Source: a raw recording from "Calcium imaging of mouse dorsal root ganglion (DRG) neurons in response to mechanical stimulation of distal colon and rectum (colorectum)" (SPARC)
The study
The authors keep mouse DRGs connected to the colorectum ex vivo, stimulate the gut mechanically and chemically, and map which sensory neurons respond and in which ganglia.

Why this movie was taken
It is one of many recordings sampling ganglia, animals and stimuli, not chosen for its content. It shows the L6 ganglion of a female, 21.7 weeks, zymosan group (treatment not explained in the record). VGLUT2 neurons express GCaMP6f, brighter when calcium rises; few serve the colon. The file name suggests graded distension (15 to 60 mmHg); "Lyr2" is probably a focal layer. Stimulus onsets are not recorded. Top: widefield fluorescence, reduced. Bottom: the same field, aligned, showing each spot's rise over baseline relative to its surroundings (black none, white 4%), lightly smoothed. It hides field-wide changes; movement, focus shifts or debris can light it up, and rings or crescents are probably dust. 175 frames, 0 to 34.8 s, one kept in 12, so brief events can be missed. Scale unknown.

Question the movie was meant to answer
Do any neurons in this ganglion change their calcium signal during the presumed colorectal distension, and if so which, when and for how long?

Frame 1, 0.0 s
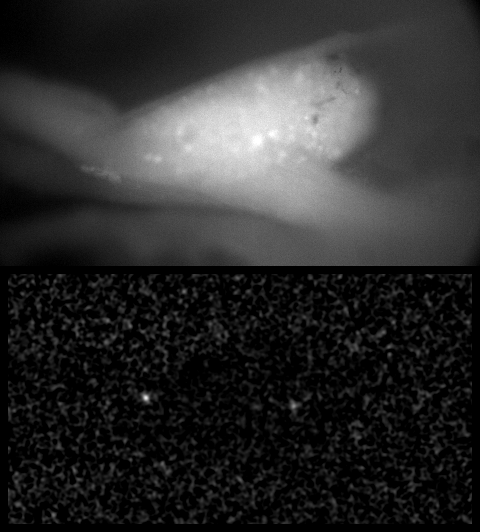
The L6 dorsal root ganglion holds the cell bodies of sensory neurons whose axons run out to the periphery and back to the spinal cord. It appears here as a swelling continuous with nerve trunk, and the rounder bright spots in it are probably GCaMP6f-expressing VGLUT2 somata near the surface, over a diffuse glow from deeper, out-of-focus cells and fibres. Resting brightness mostly reflects expression, depth and resting calcium, so the brightest soma is not necessarily an active one.

When the colorectal wall stretches, mechanosensitive endings depolarise and fire. Spikes reaching the soma open voltage-gated calcium channels, and GCaMP reports the entry, with a decay slower than the spikes themselves. Graded distension would thus probe which neurons serve the gut and how they encode load; zymosan, in other work, is used to sensitise colorectal afferents.

Most of the ganglion is now quiet, but two compact spots already exceed baseline: a stronger one toward the tapered end and a weaker one among the bright somata nearer the blunt end. They are probably two neurons with raised calcium, either spontaneously active or still recovering from earlier firing. Without a stimulus onset, one frame cannot link them to distension or exclude a focus artefact.

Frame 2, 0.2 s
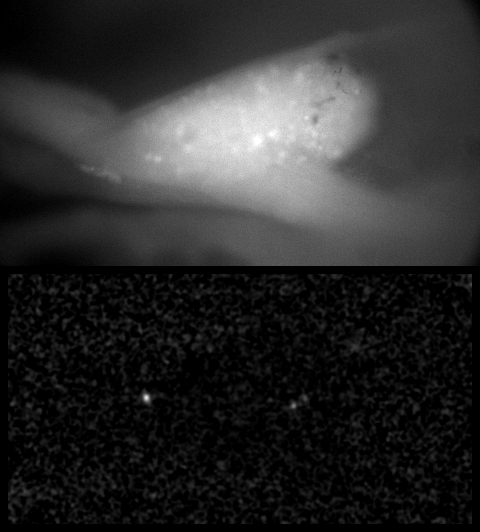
The same two neurons probably still hold calcium above baseline, and no clear new response has begun. The soma toward the tapered end stays compact, in place and about as strong as before, while the one near the blunt end remains weaker. Persistence at fixed sites makes random noise an unlikely explanation, although a steady focus offset could still mimic it.

In other neurons, GCaMP6f signals after brief firing fade over hundreds of milliseconds, and large sensory calcium loads can clear more slowly. An unchanged signal over 0.2 s therefore fits either continued firing or slow clearance, and the coming seconds should separate them.

A faint spot beside the weaker soma is too close to the background flicker to count as a third cell. The brightest resting soma shows no comparable rise, supporting the earlier point that resting brightness does not identify active neurons.

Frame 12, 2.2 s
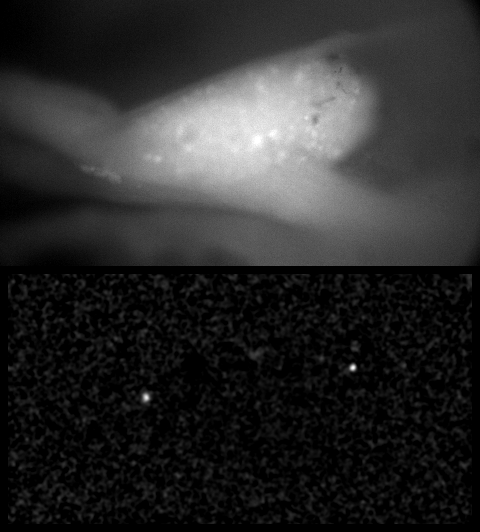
A neuron near the blunt end has probably begun firing. Its site was at background until about 1.2 s, showed a faint rise by 1.6 to 1.8 s, then brightened sharply to a compact spot by 2.2 s, now rivalling the soma toward the tapered end. A slow start followed by a steep climb fits spikes whose calcium entry outpaces clearance, as GCaMP6f sums them. It could be a colorectal afferent crossing its stretch threshold, but spontaneous firing is equally possible without a stimulus onset. Dark debris lies nearby, so a small shift remains a weaker alternative.

The weak soma seen earlier fell to background by about 0.8 s, which suggests calcium clearing after a burst that preceded the recording. Its faint neighbour faded at a fixed site too, so I may have dismissed a real cell. The tapered-end neuron has held steady for two seconds, favouring sustained firing or unusually slow clearance over the tail of a brief burst.

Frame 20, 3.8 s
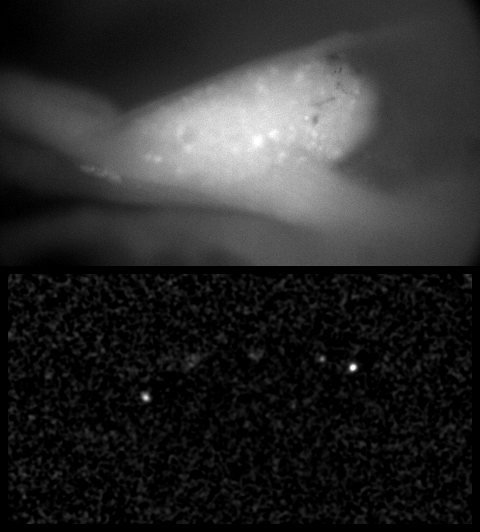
The blunt-end neuron is probably still firing, because its calcium signal dipped slightly just after 2.2 s, then recovered and has stayed high to 3.8 s. A single brief burst should have begun to fade by now in GCaMP6f, so repeated spikes probably keep replacing the calcium being cleared, although slow clearance remains possible.

A second, weaker site nearby, toward the middle of the ganglion, was barely above background at 2.2 s, became a small distinct spot by about 3.0 s and has persisted since. It may be another neuron recruited more weakly or later. Rises within a second or so of each other would suit a shared input such as wall stretch, but two cells could coincide by chance. Debris lies close by, so a small shift could also produce this weak signal.

The tapered-end neuron remains elevated, perhaps slightly weaker. The diffuse patches in mid-ganglion lack a soma-like outline and are more likely movement or focus change than responding cells.

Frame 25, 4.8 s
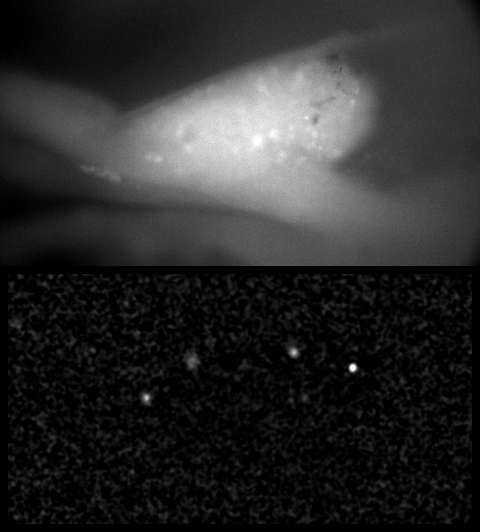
Another neuron has probably begun firing in the blunt half of the ganglion, toward its middle. Its site was barely above background at 4.4 s, then became distinct by 4.6 s and brighter at 4.8 s, a climb that fits calcium building up faster than it is cleared. The blunt-end neuron meanwhile stays strongly elevated and its soma now stands out in the raw fluorescence, which favours continued spiking over a fading burst. Staggered onsets could reflect different stretch thresholds during a rising load, but spontaneous firing remains possible.

The weak site beside the debris faded to near background by 4.4 s, so it was either a brief, weak response or a small shift. The tapered-end neuron is dimmer than at 3.8 s, suggesting that its calcium is slowly clearing as firing slows or stops.

I may have dismissed one diffuse patch too readily: the one nearer the tapered end strengthened by about 4.2 s and held its place, so it could be a deeper, blurred neuron, although local focus change is not excluded.

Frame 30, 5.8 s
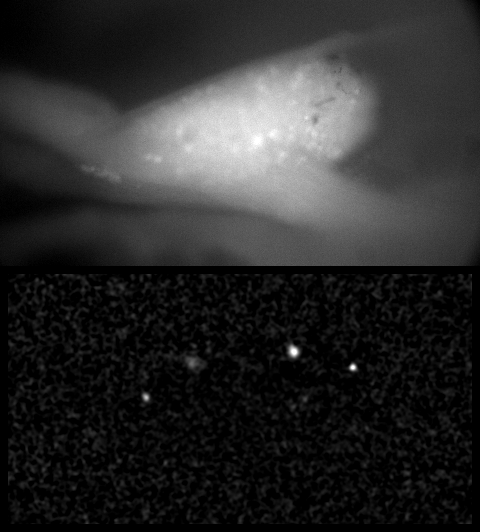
The neuron recruited last, in the blunt half toward mid-ganglion, is probably still firing, because its calcium kept climbing from 4.8 s and reached the top of the display range by about 5.4 s, where it remains. Any further rise would be hidden there. The blunt-end neuron is easing only a little: its spot shrank slightly from about 5.2 s, yet its soma is still faintly visible in the raw fluorescence. Its firing has probably slowed rather than stopped. If both serve the gut, this could be one afferent adapting while a higher-threshold one is recruited, but independent spontaneous bursts would look similar.

Their opposite trends make a single focus shift a poor explanation. The tapered-end neuron continues its slow fade, which suits gradual calcium clearance. The diffuse patch holds its strength and its centre while its edge spreads slightly toward the blunt end. A deep, blurred neuron therefore remains possible, and local tissue movement is not excluded.

Among the bright somata nearer the blunt end, the two weak sites seen at the start have returned. One flared briefly near 5.2 s, as a short burst would, and its neighbour has risen weakly and persists.

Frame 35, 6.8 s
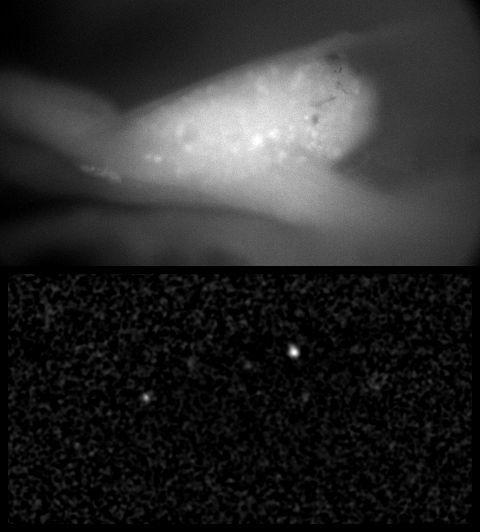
The blunt-end neuron has probably stopped firing: its calcium signal fell from bright at 5.8 s to faint at 6.2 s and was lost in the background by 6.4 s, about 4.5 to 5 s after its rise began. Such quick clearance makes slow calcium handling a poor explanation for its long plateau, so repeated spiking probably sustained it. The neuron toward mid-ganglion remained near the top of the display range, shrinking only slightly by 6.8 s, so it is probably still firing. Their divergence fits afferents with different adaptation or thresholds, but independent bursts remain possible, and local movement near the debris could have contributed to the fall.

The tapered-end neuron dimmed only slightly, so low-rate firing could be slowing its decline, or it may clear calcium more slowly. The diffuse patch faded almost to background, which does not separate a deep cell from relaxing tissue movement. A very faint mid-ganglion spot since about 6.2 s is too weak to call a response.

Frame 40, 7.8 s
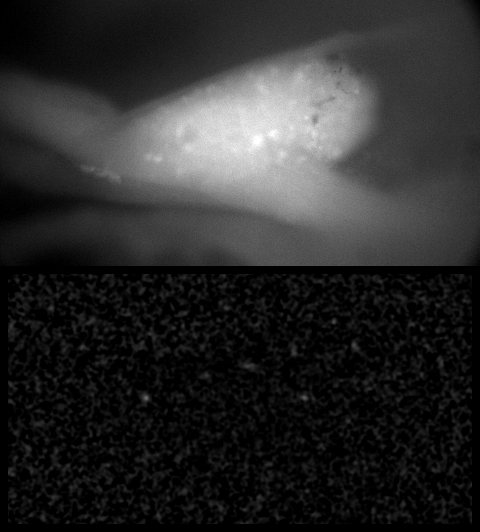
The neuron toward mid-ganglion has probably stopped firing, because its calcium signal fell steadily from near the top of the display range at 6.8 s to about a third by 7.4 s and faint by 7.8 s. This fall, with a time constant of about 0.7 s, fits calcium clearance and GCaMP6f's own decay once spikes stop replacing the load. The slight shrinking I noted at 6.8 s was therefore probably the start of its decline rather than continued firing. Its response lasted about 3 s, shorter than the blunt-end neuron's. Their staggered endings could reflect adaptation or falling gut load, but spontaneous bursts would also end independently.

The tapered-end neuron fades far more gradually and remains above background, so low-rate firing or slower clearance both remain possible. The weak, compact spot among the bright somata nearer the blunt end has now persisted since about 4.6 s at one position, perhaps a neuron firing at a low rate. The faint mid-ganglion signal became a changing streak, which favours local movement over a responding soma.

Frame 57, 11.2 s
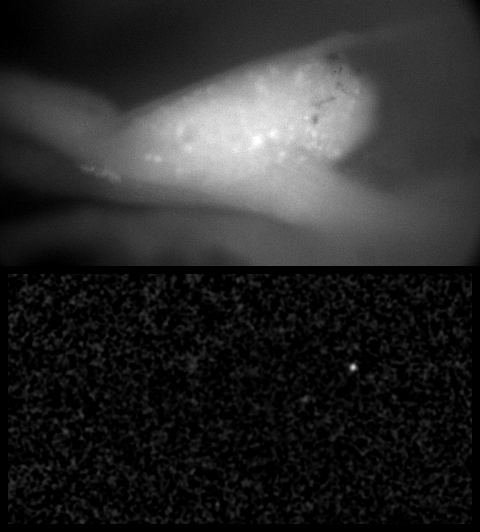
The neuron at the blunt end has probably just begun firing again: its site showed no distinct spot at 10.6 s but was compact and bright by 11.2 s. That rise within about 0.6 s fits a burst whose calcium entry quickly outpaces clearance. It sits exactly where the earlier blunt-end response was, so it is probably the same cell. A new load step could recruit it, but so could spontaneous bursting. The tissue around it barely shifted, which makes the nearby debris an unlikely cause.

The tapered-end neuron has nearly finished its long decline: it was still visible at 9.8 s and was lost in background only at about 10.6 to 11 s. Its smooth fade without a rebound, with a time constant near 3 s, fits slow clearance or gradually waning firing, and cannot separate them.

The weak spot among the bright somata blurs at moments but has held its place and level to 11.2 s, over 6 s after it rose. Sustained low-rate firing is a fair guess, though so weak a signal could also come from a small lasting change in focus. A diffuse patch near the blunt end faded, as local movement would produce. The broad patch on the tapered side returned briefly near 10.6 s at its earlier position, which keeps a deep neuron possible there.

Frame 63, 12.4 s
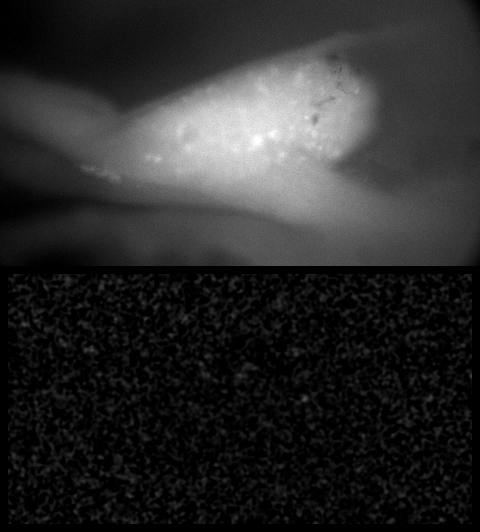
The neuron at the blunt end probably fired only a brief burst: its calcium was already falling by 11.4 s, lingered weakly to 12.0 s and was lost in background by 12.4 s. The signal lasted roughly 1.5 s, against about 5 s for the earlier response at this site. A few spikes followed by calcium clearance and GCaMP6f decay would produce this. It could be a transient response to a change in gut load, but a spontaneous burst remains possible.

As it faded, the neuron in the blunt half that was active near 6 s probably fired a weaker burst. A spot appeared at its position at about 11.8 s, peaked near 12.0 s and was faint by 12.4 s. The matching place makes local movement a poorer explanation.

The faint compact spot among the bright somata nearer the blunt end persists, perhaps through low-rate firing, but it does not build. Strong activity has now largely stopped across the ganglion.

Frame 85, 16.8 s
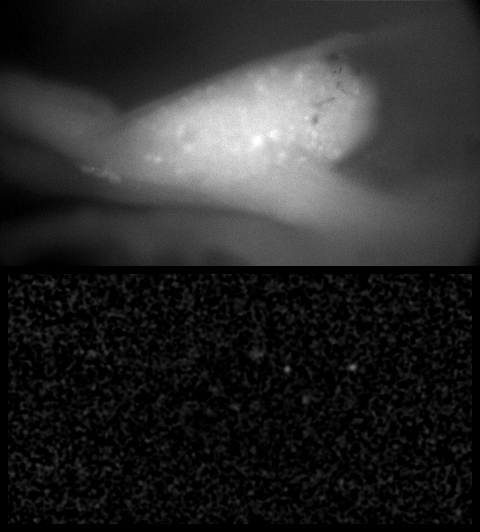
Two neurons are probably firing after about two seconds with no clear burst: one toward mid-ganglion in the blunt half, the other at the blunt end. They did not start together. The mid-ganglion site, silent earlier, crept up from about 13.2 s, was distinct by 15.0 s and has stayed elevated to 16.8 s, as a slowly rising or steady low firing rate would produce. It lies apart from the blunt-half cell active near 6 s, so it is a newly active neuron. The blunt-end site, the same place as before, only flickered until it brightened at about 15.4 s, sank into background at 16.0 s and was brighter again at 16.8 s. That suggests two short bursts with calcium clearance between them.

A new gut load could drive one afferent steadily and the other intermittently, but the gradual climb of one and the bursts of the other fit independent firing equally well.

The spot among the bright somata stays weakly elevated, now about 12 s after it rose, without building. The mid-ganglion patch stays diffuse and moves between two neighbouring positions, so local movement is the likelier cause there.

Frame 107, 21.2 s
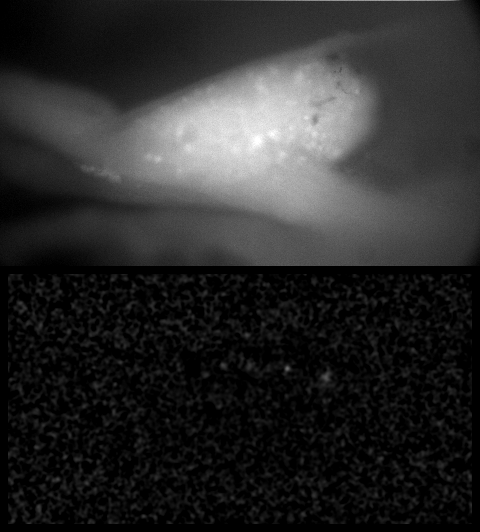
The neuron at the blunt end probably fired its strongest burst since 15 s and then fell almost silent. Its calcium was weak at 17.6 s, reached the top of the display range by about 18.2 to 18.4 s, had fallen to about a third by 19.0 s and was lost in background by 19.4 s, apart from a faint flicker near 20.6 s. After the rises at 15.4 and 16.8 s, this fits intermittent bursting, with calcium cleared between bursts, more than steady load-driven firing, although phasic responses to gut movement could look similar.

The neuron toward mid-ganglion probably keeps firing at a low, varying rate: its signal dipped at 18.8 s, recovered by 19.8 s and persists, about 8 s after its climb began.

Between them, a broader signal rose from about 18.2 s, peaked near 19.2 s and has held its place, weakening slightly by 21.2 s. It may be a deeper neuron blurred by overlying tissue, but dark debris lies beside it, so a lasting small shift is a serious alternative. The weak spot among the bright somata faded after about 18 s, ending some 13 s of weak elevation, and the diffuse mid-ganglion patches still do not resolve into somata.

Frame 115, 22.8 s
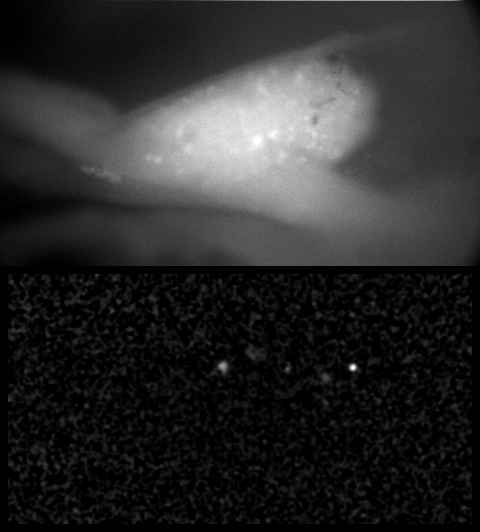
The neuron at the blunt end has probably fired another strong burst: its site was at background through 22.2 s, then reached the top of the display range by 22.6 s and stayed there at 22.8 s. The silence I noted at 21.2 s was therefore a pause, and repeated bursts of varying size favour intermittent firing over a steady response to load. The abrupt, compact rise makes a shift near the debris less likely.

Toward mid-ganglion, on the tapered side, a faint site climbed slowly from about 20.6 s into a distinct spot by 22.6 s. It was among the patches I said did not resolve into somata, and it now looks more like a neuron building calcium through lower-rate firing. The diffuse patch beside it also strengthened but changes outline, so local movement could contribute there.

The neuron in the blunt half that rose near 15 s is a little dimmer than at 22.4 s but still elevated. Its signal has fluctuated around this level for over 7 s, so it is probably still firing at a low rate. The broad signal beside the debris weakens.

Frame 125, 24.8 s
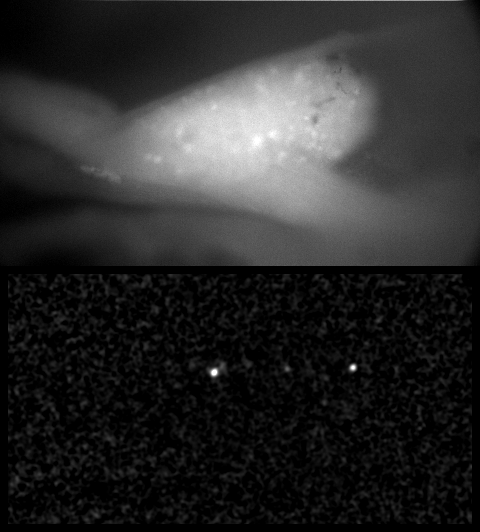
A new neuron toward mid-ganglion, on the tapered side, has probably begun firing strongly. Its site was at background until 23.2 s, showed faintly at 23.4 s, reached the top of the display range by about 24.2 s and has held there, and its soma now stands out in the raw fluorescence. This fast, compact rise fits spikes adding calcium faster than it is cleared, and makes local movement a poor explanation.

It lies right beside the site I described at 22.8 s, which has faded as it rose. They are probably two cells, the first deeper and blurred, although the bright neighbour could depress its surroundings-relative signal.

The blunt-end neuron stayed near the display limit to 24.4 s and shrank slightly by 24.8 s. Lasting over 2 s, this is longer than its recent bursts, so firing was probably more sustained. Two strong responses about a second apart would suit a rising gut load, but coincidence remains possible. The broad signal beside the debris has disappeared, and the neuron in the blunt half lingers only weakly.

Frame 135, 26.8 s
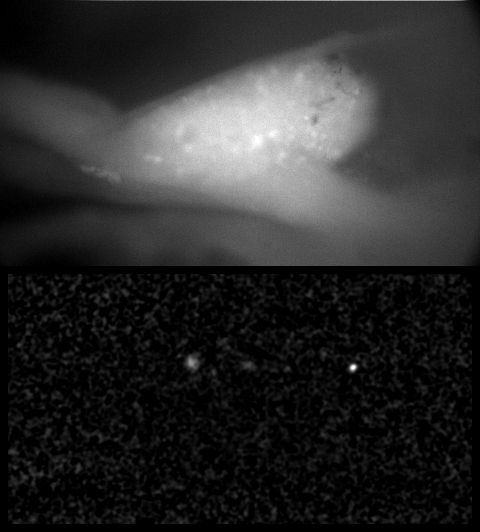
The tapered-side neuron toward mid-ganglion has probably stopped firing: its calcium stayed near the display limit to 25.4 s, was falling by 25.8 s, and was almost lost by 26.8 s. This decline over about a second fits clearance and GCaMP6f decay, ending a response of roughly 3 s. Its fainter neighbour did not reappear, so that cell's earlier fade was probably real rather than masked by the brighter one.

The blunt-end neuron dipped slightly near 25.8 s, then strengthened, and remains high over 4 s after onset. Continued spiking probably sustains it, as in its long early response, so the shrinking at 24.8 s was not the start of its decline.

Just toward the tapered end from the fading neuron, a broad signal grew from about 25.8 s to 26.8 s. It may be a deeper, blurred neuron being recruited, but its soft outline leaves local movement open. The neuron in the blunt half has sunk to near background. This turnover could reflect different adaptation to gut load or independent bursts.

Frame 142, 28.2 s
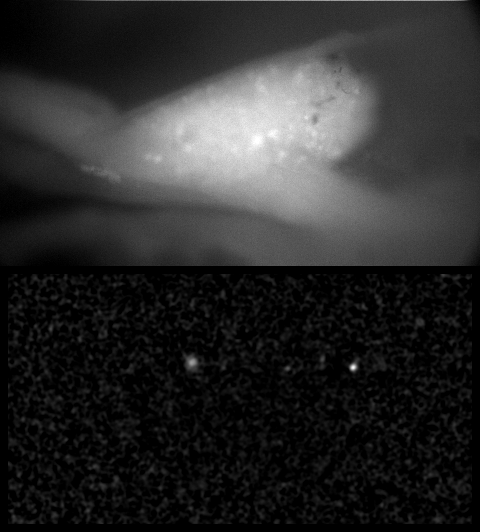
The site I called a broad signal, in mid-ganglion on the tapered side, is probably a neuron still firing. Its calcium rose further from 26.8 s, was highest around 27.2 to 27.8 s, and eased slightly by 28.2 s. It stayed rounded and in place for over two seconds, at the same position as the broad patch of 4 to 6 s, which makes local movement less convincing than I suggested, and its soft edge would suit a deeper soma blurred by overlying tissue. The slow rise and plateau fit modest, repeated spiking.

The blunt-end neuron's calcium dropped clearly by 27.6 s, then recovered from 27.8 s, now over 5 s after onset. A brief pause letting clearance overtake entry, followed by renewed spikes, would produce this, so its firing is probably uneven rather than steady.

A small, weak spot between it and mid-ganglion rose from about 27.0 s, peaked near 27.7 s and is fading. It lies where the weak response near 3 s was, so the same neuron has probably fired another short burst, although the debris nearby still leaves a shift possible. The diffuse mid-ganglion patch faded by 28.2 s without resolving into a soma.

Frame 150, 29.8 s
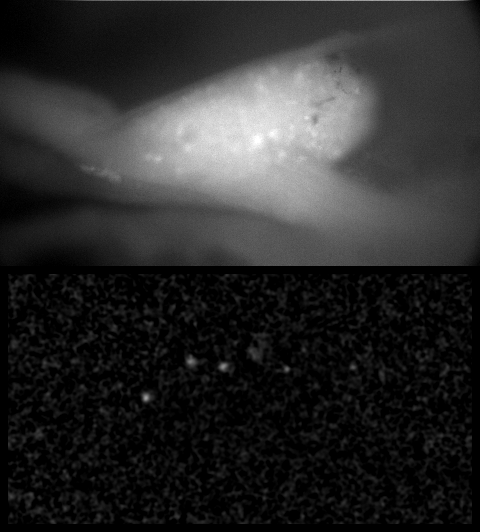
The tapered-end neuron has probably begun firing again: its site was at background through 29.0 s, distinct by 29.6 s and brighter by 29.8 s, as calcium entry outpaced clearance. The position is that of the cell active at the start. A second soma-like site, in mid-ganglion beside the blurred neuron, rose more gently from 28.2 s and has persisted, which suits lower-rate firing. It is probably the cell that climbed slowly to 22.8 s, because it sits at that cell's position rather than at that of the neighbour that fired strongly near 24 s.

The blunt-end neuron has probably stopped. Its calcium stayed high to 29.2 s, then fell to faint by 29.8 s, ending its longest response, about 7 s. The blurred neuron fades only slowly, so its firing is probably waning.

Activity thus moves between cells rather than rising and falling together, which fits differing thresholds and adaptation or independent bursts. The diffuse mid-ganglion patch has returned with an irregular outline, so local movement remains likely there.

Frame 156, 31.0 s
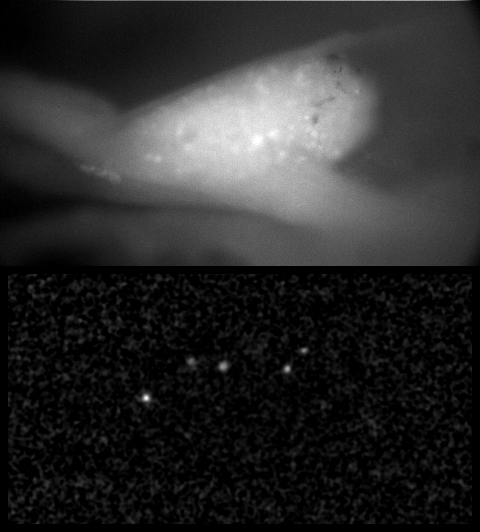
The tapered-end neuron is probably still firing: its calcium climbed from 29.8 s to a strong, compact peak by about 30.6 s and has held there to 31.0 s. The slower final climb and plateau suit repeated spikes whose calcium entry has come to balance clearance.

Two sites in the blunt half are joining it. One was barely above background at 29.8 s, became distinct by about 30.4 s and has persisted. It lies close to the cell active near 6 s but is displaced by more than a soma's apparent width, so it is probably a newly active neuron. The other is the neuron weakly elevated since about 15 s; it strengthened from about 30.6 s, as it would if its firing rate rose. Nearby debris leaves a small shift possible for the first.

The blurred neuron fades slowly while its neighbour strengthens slightly, so their firing has probably diverged. The blunt-end neuron stays silent, and the diffuse patch has faded again without forming a soma. Several cells now overlap in activity, which would suit a shared gut input, but their staggered onsets also fit independent bursts.

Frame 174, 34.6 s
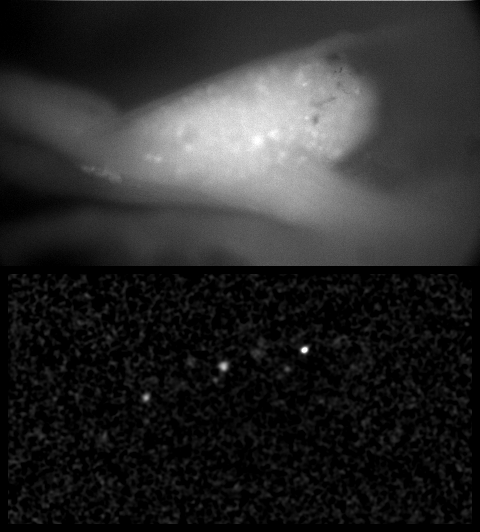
Firing in the blunt half is now probably concentrated in one neuron. Of the two that joined at 31.0 s, the one nearer the blunt end dipped at 32.2 s, then climbed to the top of the display range by about 33.4 to 34.0 s, and its soma now stands out in the raw fluorescence. Its partner peaked near 31.3 s, eased, and faded after 33.6 s, so its calcium entry has probably dropped below clearance. Their opposite trends make a shared shift near the debris unlikely.

Two short events came and went. At the blunt end, the recurrent neuron brightened at 32.2 s but was absent at 31.6 s and faint by 32.8 s, while a weaker, elongated spot beside the debris peaked with it. On the tapered side toward mid-ganglion, a new compact spot appeared at 33.4 s, was brightest at 33.6 to 33.8 s and is nearly gone, as a burst of about a second in another neuron would produce. It is separate from both cells that fired there around 23 to 26 s.

The tapered-end neuron dims gradually after 32.2 s, resembling the slow decline at the start, at the same position. The blurred neuron is faint, while its neighbour has stayed active for about 6 s and is still strengthening.

Many neurons changed calcium, some for about a second and some for much longer, but without stimulus times, gut-driven and spontaneous firing remain inseparable.

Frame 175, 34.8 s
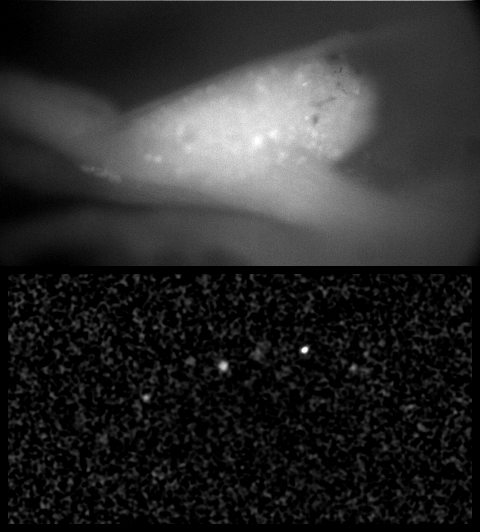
The system changed little over this last 0.2 s: two neurons probably keep firing as the recording ends. The cell in the blunt half stays at the top of the display range, and its soma still stands out in the raw fluorescence. The mid-ganglion cell beside the former blurred neuron holds its calcium almost unchanged, which suits entry still balancing clearance. Their full response durations therefore remain unknown.

The tapered-end neuron dims further, continuing the decline noted since 32.2 s, so its calcium is probably still being cleared as firing slows or stops. The partner in the blunt half, already weak at 34.6 s, is now lost in background.

At the blunt end, a faint spot may be a small burst beginning, but the background flicker is also stronger in this frame and debris lies close by, so I would not count it as a response.

